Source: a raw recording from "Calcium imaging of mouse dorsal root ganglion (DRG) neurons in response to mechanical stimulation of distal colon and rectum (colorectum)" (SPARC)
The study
The authors keep mouse colorectum, spinal nerves and T12 to S1 DRGs connected in a chamber with 32–34°C Krebs solution. They stimulate the colorectum mechanically (distension, mucosal shear), then chemically (acidic hypertonic solution, inflammatory soup), to characterise colorectal afferents and map their cell bodies.

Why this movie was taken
It is one of many recordings testing which DRG neurons respond to colorectal stimuli. This is the L1 ganglion of mouse 20200924 (saline group; sex and age not given). The file name indicates graded distension, 15 to 60 mmHg; 'Lyr1' probably means a focal layer. VGLUT2 sensory neurons express GCaMP6f, brighter when calcium rises; only a small share of a ganglion's neurons serve the colon. Left: widefield fluorescence, reduced in size. Right: the same field, aligned, showing each spot's rise over its baseline relative to its surroundings (black none, white 6%), lightly smoothed. It hides field-wide changes; focus shifts, movement or debris can light it up, and rings or crescents during shifts are probably dust. 175 frames, one in 7 of 1225, so brief events can be missed. No time stamps, stimulus onset times or reliable scale; complete recordings last about 30 to 35 s.

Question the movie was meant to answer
Do any neurons in this ganglion change their calcium signal during colorectal distension, and if so, where and when?

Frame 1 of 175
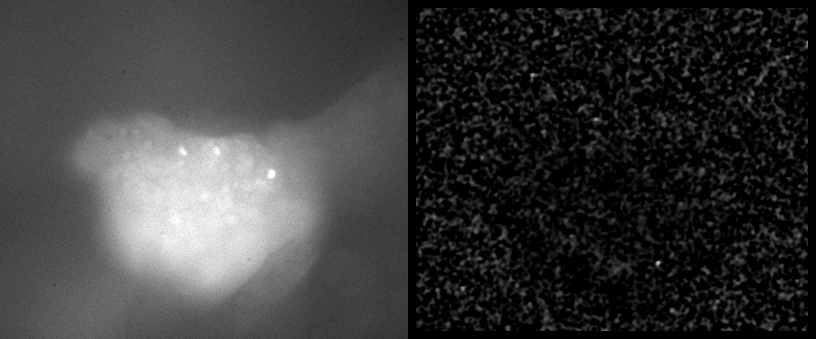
The L1 dorsal root ganglion holds the cell bodies of sensory neurons, each sending one branch to the periphery and another to the spinal cord. A few of them innervate the colorectum, where stretch of the gut wall opens mechanically gated channels in their endings. If the depolarisation is strong enough, spikes travel along the spinal nerve to the ganglion. Spikes that invade the soma open voltage-gated calcium channels, and GCaMP6f in the VGLUT2 neurons brightens within a fraction of a second, then dims as calcium is cleared. Graded distension therefore asks which somata fire, and perhaps at which pressure.

At this point the ganglion appears to be at rest. Rounded somata crowd its upper part, while the brighter, hazier body probably sums fluorescence from out-of-focus neurons below, and a paler nerve or root leaves on one side. Three somata near the upper margin are already bright, yet none stands out on the change map, so their brightness is a standing level: strong GCaMP6f expression, or raised calcium in stressed or injured cells, rather than a new response. The map shows only scattered, noise-like specks, with no soma-sized rise within the ganglion. This single frame cannot reveal whether distension has begun.

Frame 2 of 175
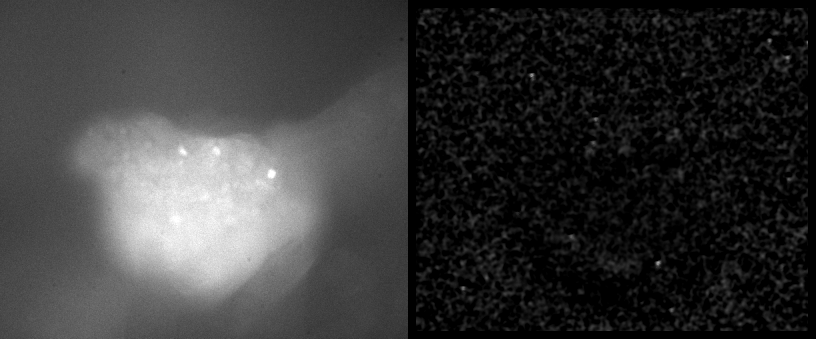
The ganglion remains quiet over this short step, roughly 0.2 s if the recording has the usual length. No soma shows a calcium rise that stands clear of the background flicker. The three bright somata near the upper margin keep their brightness and positions, which fits the standing signal described before. The map has only faint patches close to two of them, no stronger than the surrounding flicker. A slight tissue shift would produce these at the edges of bright cells, so they do not count as firing.

A burst of spikes could raise somatic GCaMP6f fluorescence within such an interval, so the missing rise suggests that no neuron in focus has just begun firing strongly. A lone spike, or activity in deep, blurred cells, could still escape detection. The colorectum may not yet be distended, the pressure may be below threshold, or these neurons may serve other targets; this interval cannot separate those possibilities.

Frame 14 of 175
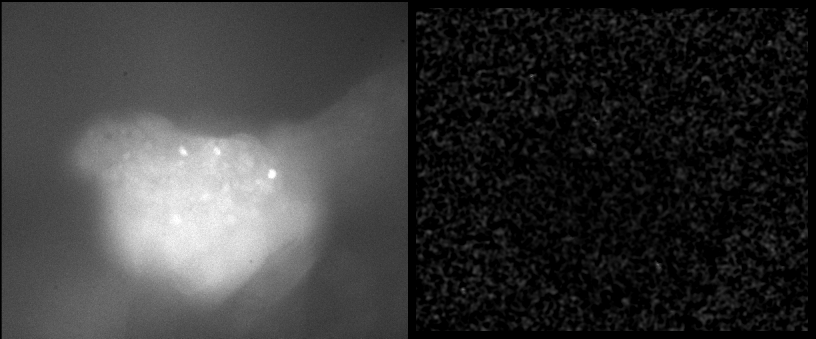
The ganglion's neurons stay quiet for about two more seconds, assuming the usual recording length, while the preparation makes its first move. No soma shows a calcium rise that outlasts the flicker, and the three bright somata near the upper margin hold their brightness. That strengthens the reading of a standing signal, though it cannot separate strong GCaMP6f expression from chronically raised calcium.

About two thirds of the way through, the ganglion shifts by roughly a third of a small soma's diameter within about half a second and stays there. The pinpoint specks on the map, some outside the ganglion, weaken together at that moment, because they mark dust dots against the tissue's earlier position; they do not report neurons clearing calcium. In two other distension recordings of this series, one from this ganglion at another focus and one from an L6 ganglion, a shift begins at almost the same point, and in the L6 ganglion several neurons brighten with it. This is therefore probably the first distension step tugging on the nerves.

In colorectal afferents, GCaMP6f usually takes 1 to 2 seconds to return to baseline after a spike [PMC6513768], so sustained firing in a focused cell should soon show. Deep, blurred somata could still go unseen.

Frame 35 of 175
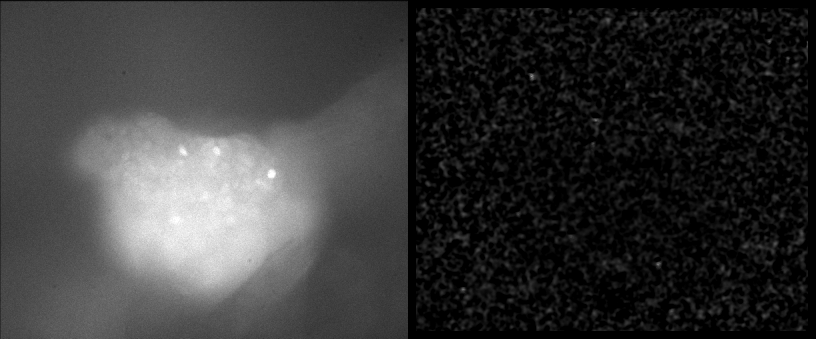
The ganglion still shows no neuronal response over roughly four more seconds, if the recording has the usual length. No soma rises and stays above the flicker, and the three bright cells near the upper margin keep their standing level.

Mechanically, this is a hold followed by a release. The ganglion keeps the position it took up at the first shift for most of the interval, then moves back part of the way in the last half second. Pinpoint specks return on the map where they were before. Two coincide with dark dust dots in the fluorescence view, one of them outside the ganglion, so they report movement, not neuronal calcium.

The hold lasts roughly four to five seconds, close to the 5-second steps used in earlier colorectal recordings of this kind [PMC6513768]. A mild first distension step that is now ending therefore fits better than bath flow or drift, though no pressure trace confirms it. If so, focused neurons did not answer it: the pressure was below their threshold, or they serve other targets. Faint, broad patches at the end are too weak to assign to a neuron.

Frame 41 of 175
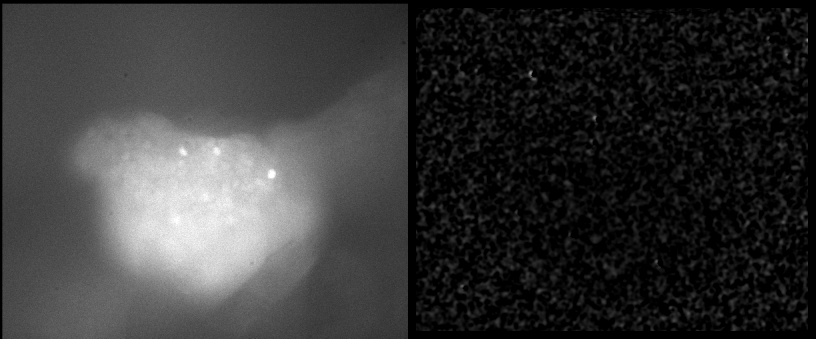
No neuron visibly responds over roughly another second, if the recording has the usual length. The three bright somata near the upper margin hold their standing level, and the map shows no soma-sized rise that persists above the flicker. A faint, broad patch in the hazy lower ganglion fades within about half a second; it is too weak and diffuse to count as firing by deep neurons.

The ganglion rests near its released position for most of the interval, then jumps in the last step, in the same direction as the first shift and beyond it. The specks on the map become small crescents beside the dark dust dots, which places the dust on the optics rather than on cells.

So quick a move argues against drift. It is probably the onset of a second, stronger distension step pulling on the spinal nerve, since the two other distension recordings examined shift at almost the same point; a gut contraction or bath disturbance is less likely to recur on that schedule. A single recorded frame is too short to judge whether any afferent will answer.

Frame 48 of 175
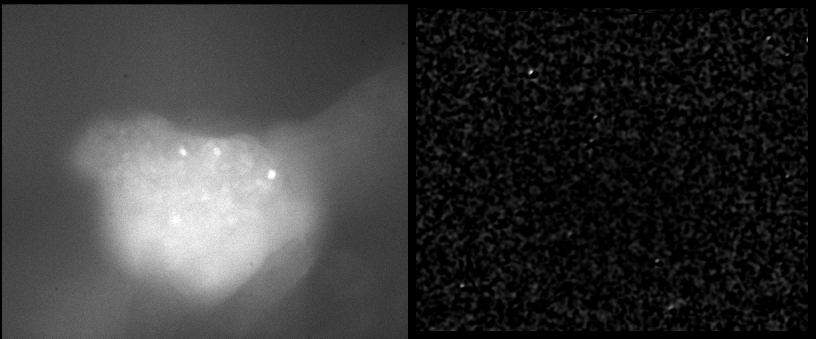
The ganglion still shows no neuronal response over a further second or so, if the recording has the usual length. The three bright somata near the upper margin keep their places and their standing brightness, and no soma-sized rise builds and persists on the map. Any colorectal afferents in focus are therefore probably still silent.

The tissue completes its shift in the first step and then holds: the pinpoint signals beside the dust dots stay up throughout, both over the ganglion and outside it. A faint streak beyond the ganglion's lower edge appears only at the end and cannot be assigned to a neuron.

A quick shift followed by a steady hold fits a maintained pull from a distended gut, probably a second pressure step, better than slow drift. In earlier recordings of this kind, a single spike usually raised somatic GCaMP6f by more than 3% [PMC6513768], so brisk firing in a focused afferent should already stand out here.

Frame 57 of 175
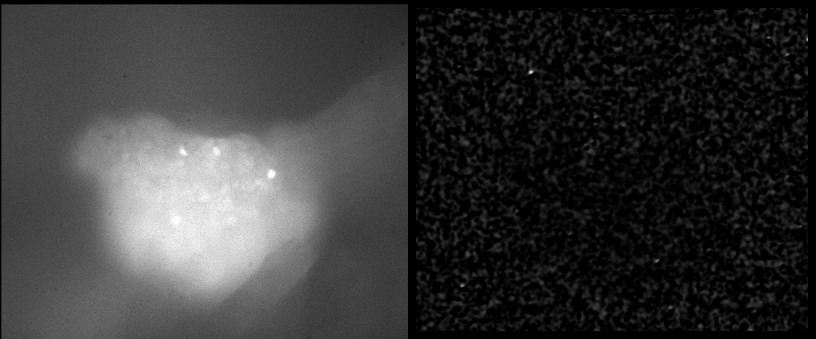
The ganglion stays without a detectable neuronal response for nearly two more seconds, if the recording has the usual length. The three bright somata near the upper margin keep their standing level, and no soma-sized rise builds on the map. A faint mark beside the leftmost of them is thin and no stronger than the flicker, so it fits a bright cell's edge moving slightly better than that neuron firing.

The preparation keeps its displaced position. The streak beyond the lower edge fades early and single specks fluctuate, but the dust dots as a group stay offset from the tissue by the same amount, so the probable pull has not relaxed.

The continuing silence makes strong, sustained firing by focused neurons unlikely here. If the gut is distended, the pressure is still below their threshold, or the afferents serving it have somata elsewhere or too deep to resolve.

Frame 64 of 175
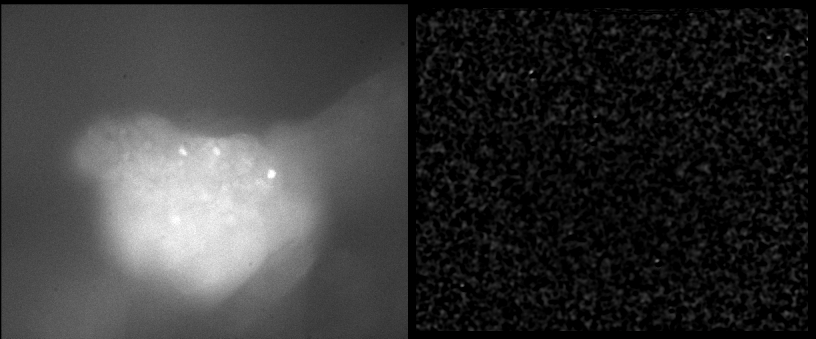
The ganglion remains without a detectable neuronal response for a little over another second, if the recording has the usual length. The three bright somata near the upper margin hold their standing level, and no soma-sized rise builds among the neurons around them.

The faint mark beside the leftmost bright soma disappears, returns weakly and is gone by the end. Because it stays thin and the soma itself does not brighten, it still fits a bright edge moving slightly better than calcium entering with spikes and then being cleared.

The displaced position persists almost to the end. Only in the last frame do the specks, on and off the tissue, clearly weaken together, the first sign that the pull is about to let go. By then the hold has lasted roughly four to five seconds, much like the first one, which fits a timed distension step better than drift.

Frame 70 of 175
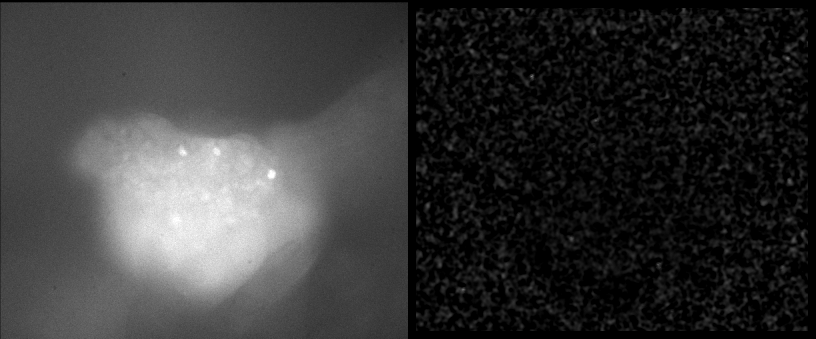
The ganglion is released quickly and then rests, and its neurons still show no detectable response over roughly another second, if the recording has the usual length. The dust specks drop to the flicker within the first step or two as the tissue returns most of the way. So abrupt a release after a steady hold fits a pull being removed, probably the end of a second distension step, better than slow easing.

The three bright somata near the upper margin hold their standing level, and no neuron around them shows a soma-sized rise that builds and persists. With the tissue back, a neuron that had fired hard until the release should still glow while it clears its calcium; none does. A faint point over the hazy lower ganglion in the last two frames is smaller than a soma and lies close to an earlier speck, so it is more likely residual movement than a deep neuron firing.

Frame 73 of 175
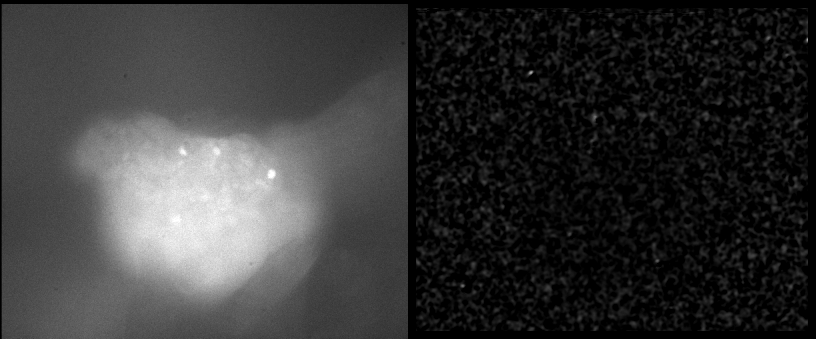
The ganglion still shows no detectable neuronal response over roughly another half second, if the recording has the usual length. The three bright somata near the upper margin keep their standing level, and no neuron around them shows a soma-sized rise. The faint point over the hazy lower ganglion fades to the flicker without growing, which gives no support for a deep neuron firing.

The preparation itself moves again in the last step. Several pinpoint specks appear together, over the ganglion, just above its margin and outside it, each beside a dark dust dot. The move takes about 0.2 s, too abrupt for slow drift. It is the third such onset and follows the second by about the same time as the second followed the first, so a third distension step pulling on the nerves is the likeliest cause; recurring gut contractions could also do this. No focused afferent has answered yet.

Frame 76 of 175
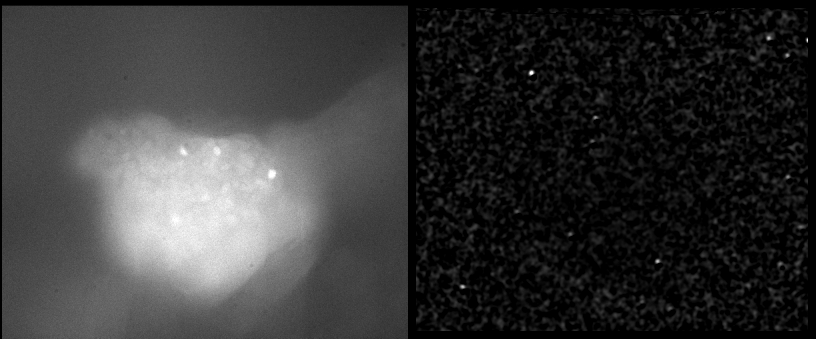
The ganglion is displaced further and then held there, while its neurons still show no detectable response over roughly another half second, if the recording has the usual length. The specks beside the dust dots brighten sharply in the first step, with more appearing over the tissue and outside it, and then stay nearly level. Because they rise together on and off the ganglion, they report movement of the whole preparation, not calcium in scattered cells.

A quick shift followed by a plateau looks more like a maintained pull than a passing jolt. A pressure step that keeps the colorectum stretched could produce it through the attached nerves, but a settling of the tissue or a bath disturbance could too.

The three bright somata keep their standing level, and no soma-sized rise appears around them. If this is distension, focused afferents have either not reached threshold or are firing too sparsely to detect; slower calcium build-up could still follow.

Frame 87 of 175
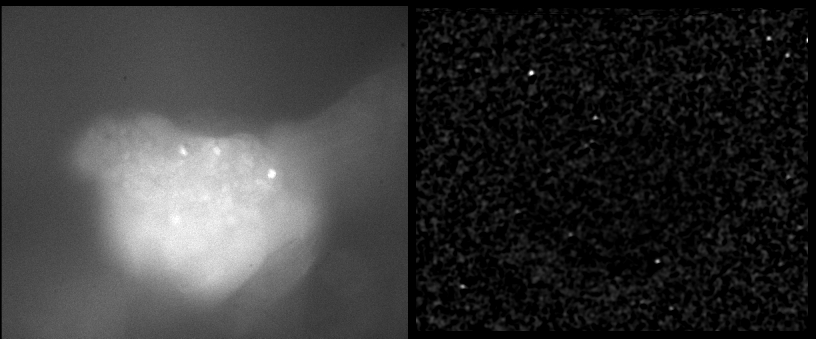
The ganglion stays in its displaced position for about two more seconds, if the recording has the usual length, and still no neuron visibly responds. The specks beside the dust dots, on and off the tissue, persist with only small fluctuations. This makes a passing jolt less likely: the preparation is either under steady pull, as a distended colorectum could exert through the nerves, or has settled in a new position.

If a pressure step did cause the shift, a focused afferent firing steadily should by now have accumulated somatic calcium, since GCaMP6f signals build up over repeated spikes. No soma-sized rise appears, and the three bright somata keep their standing level. Slower calcium build-up, left open in the last note, therefore gains no support. A broad, faint patch over the hazy lower ganglion comes and goes near the flicker level, too diffuse to assign to deep neurons. Sparse spiking, or afferents with somata out of focus or in other ganglia, remain possible.

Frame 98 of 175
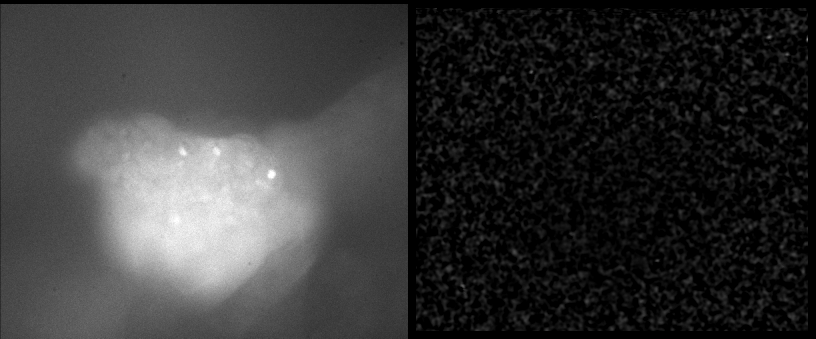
The ganglion springs back towards its earlier position at the end of this interval, and its neurons still show no detectable response. The specks beside the dust dots stay nearly level for about two seconds, if the recording has the usual length. They then collapse almost to the flicker within one or two recorded frames, on and off the tissue.

An abrupt shift, a hold of roughly four to five seconds and an abrupt release fit a pull applied and removed better than tissue settling or slow drift. It is the third in a row with the same duration and spacing, and each has moved the ganglion further than the last. That is what graded, increasing distension steps tugging on the nerves should do, though no pressure trace confirms it.

If so, focused neurons stayed below detectable firing during the pull, with no sign yet of an off-response. The three bright somata keep their standing level. The faint lower patch also disappears on release, so it was probably motion rather than deep firing.

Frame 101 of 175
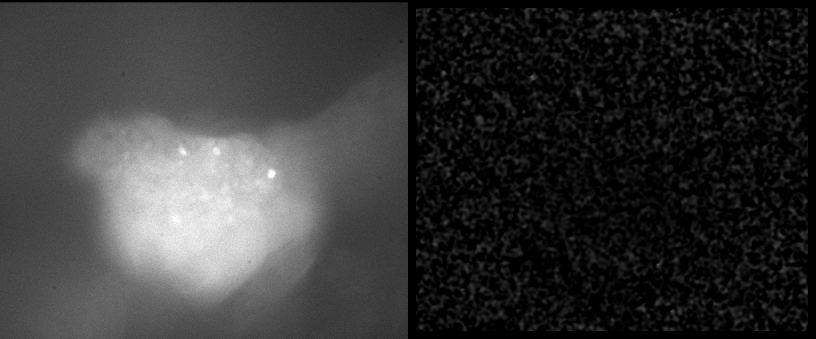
The ganglion rests near its earlier position after the release, and its neurons stay silent for roughly another half second, if the recording has the usual length. The specks beside the dust dots remain at or near the flicker, with only a faint one returning outside the tissue at the end, so the pull has not resumed.

This still period is a useful check on the displaced phase, when motion might have masked a weak response. In other sensory neurons, GCaMP6f signals outlast a strong spike train by several hundred milliseconds or more, so an afferent that had fired hard until release should probably still glow as it cleared its calcium. No soma shows such a fading tail, and none begins an off-response. The three bright somata keep their standing level. Sparse spiking or deep, blurred afferents remain possible, and distension is still only the probable cause of the pull.

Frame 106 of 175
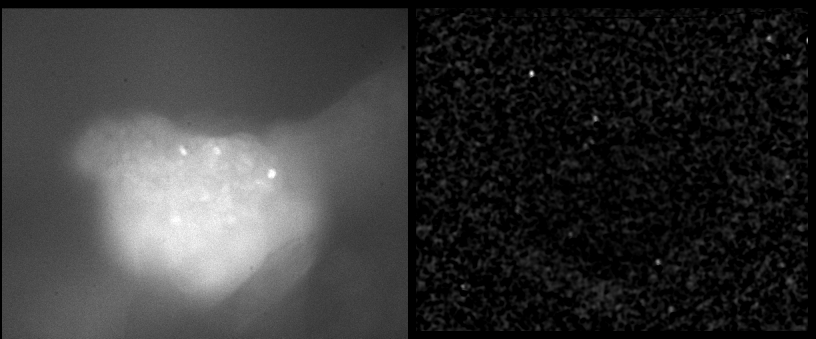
The ganglion is abruptly displaced again after about a second and a half of rest, and no neuron has visibly responded. It lies still until the last step; then, within about 0.2 s if the recording has the usual length, specks appear beside the dust dots on and off the tissue, and the ganglion's image needs a larger alignment shift. This is the fourth such onset, each about six seconds after the one before. That regular spacing, shared with the two other distension recordings examined, makes successive distension steps pulling on the nerves much likelier than gut contractions, although no pressure trace confirms it. The jump is already the largest so far, as a top pressure step would produce.

A faint, broad patch returns over the lower ganglion with the movement, supporting motion over deep firing. The three bright somata keep their standing level, and no soma-sized rise accompanies the onset. One frame is too early to rule out a response: a higher-threshold afferent could still begin firing. Many colorectal afferents of the splanchnic pathway, which reaches the cord at thoracolumbar levels including L1, are high-threshold [PMC12401814].

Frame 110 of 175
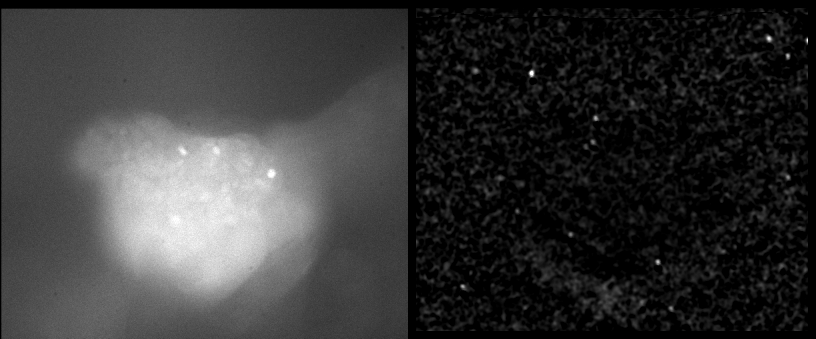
The ganglion is held in its new position for most of another second, if the recording has the usual length, and its neurons still show no detectable response. The specks beside the dust dots strengthen a little in the first step and then stay nearly level, on and off the tissue. This is the same quick shift and plateau as the last displacement but larger, so a maintained pull, probably from a fourth and strongest distension step, remains the best reading.

The broad, faint patch strengthens slightly and now forms an arc along the ganglion's lower border rather than filling its interior. A displaced tissue edge would do this, which further weakens the case for deep neurons firing.

A focused afferent recruited at the onset and firing briskly should probably have begun to load its soma with calcium by now. None brightens, and the three bright somata keep their standing level. A slowly recruited or sparsely firing neuron could still be missed this early in the hold.

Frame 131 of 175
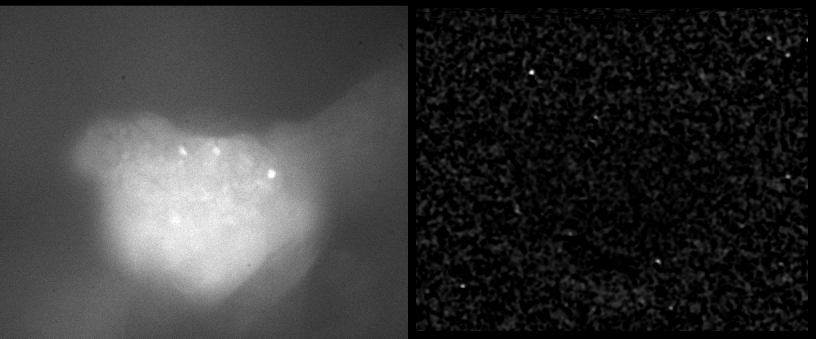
The ganglion is held displaced for most of this interval, then starts to ease back, and its neurons never visibly respond. The specks beside the dust dots and the arc along the lower border stay nearly level for about three seconds, if the recording has the usual length. By the last frame both have weakened, and the image needs a smaller alignment shift. The hold has lasted roughly four to five seconds, like the previous one, which strengthens the idea of timed distension steps pulling on the nerves, though no pressure trace confirms it. The return is still partial, since several specks remain.

The arc fades along with the specks, so it reports tissue movement or defocus rather than deep neurons clearing calcium.

This hold gave a slowly recruited afferent time to load its soma, yet no soma-sized rise built up, and the three bright somata keep their standing level. Delayed, sustained firing in focused neurons is therefore unlikely; sparse spikes or deep, blurred afferents could still escape.

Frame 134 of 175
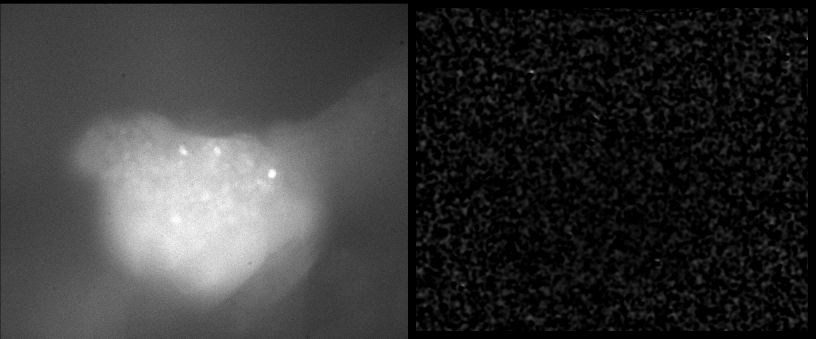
The ganglion finishes returning within about half a second, if the recording has the usual length, and its neurons still show no detectable response. The specks beside the dust dots fall step by step, on and off the tissue, to faint crescents, so the return is nearly complete. A fourth onset, hold and release of the same length as the others, and the largest, again fits timed and graded distension steps pulling on the nerves, though no pressure trace confirms it. Four steps are what a 15, 30, 45 and 60 mmHg series contains, so the stimulus is probably over.

As after the previous releases, the now still tissue is a fair test for responses hidden by motion. No soma carries a fading calcium tail, as an afferent firing hard until release probably would, and no off-response has begun. The three bright somata keep their standing level. If the pulls are distension, focused neurons have probably stayed silent through all four steps; deep, blurred afferents remain untested.

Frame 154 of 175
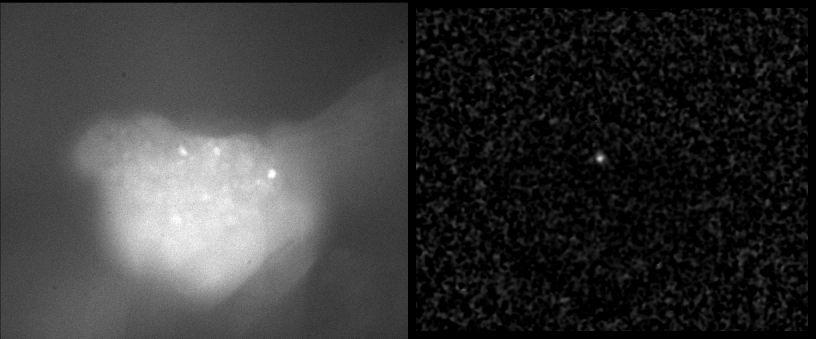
One neuron in the upper ganglion now brightens, the first convincing calcium rise in this recording. The preparation lies nearly still for about two and a half seconds, if the recording has the usual length. A compact spot then appears just beside the leftmost bright soma, toward the middle one. Its fluorescence jumps to nearly 3% above its earlier level within about 0.2 s, and reaches about 4% over the next half second or so. It is rounded, roughly soma-sized and on tissue, while the dust specks stay near the flicker, so calcium entry during spiking explains it better than movement. The first jump is about the size of a single-spike signal in earlier recordings of this kind [PMC6513768], and the further growth suggests repeated spikes. It is a neighbour of the bright soma, not that cell itself.

Its timing argues against a direct response to distension. The cell stayed flat through all four probable steps, and the rise starts more than three seconds after the last release, with no new displacement. In the L6 recording of this series, responding neurons brightened during the pulls and fell silent after the last one. Spontaneous firing is therefore the likeliest reading; a delayed gut contraction or a very late after-effect of the strongest step remains possible.

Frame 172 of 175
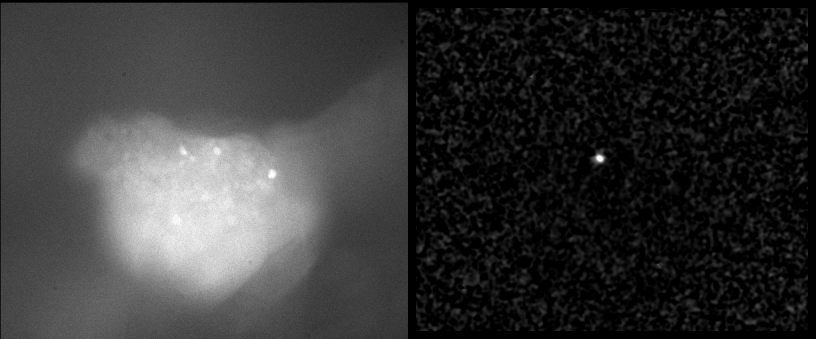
The neuron beside the leftmost bright soma keeps its calcium high for about three more seconds, if the recording has the usual length. Its fluorescence climbs from about 4% to 7% above its earlier level in the first half second, reaches about 9% after roughly another second, then eases to about 7% and stays there. The map's 6% ceiling hides this crest. The cell is now visible in the fluorescence view as a separate small bright soma, confirming that it is a neighbour of that cell.

In colorectal DRG somata, GCaMP6f usually returns to baseline 1 to 2 seconds after a spike and sums when spikes come faster [PMC6513768], so this cell is probably still firing, perhaps a little more slowly. Slow clearance could look similar: in another recording of this ganglion, one neuron's signal took well over ten seconds to fade. A rise linked to injury is also possible.

No other neuron joins it, and the dust specks stay near the flicker, which argues against movement as the cause. No new pull occurs, so nothing here ties the activity to distension; spontaneous firing remains the simpler explanation.

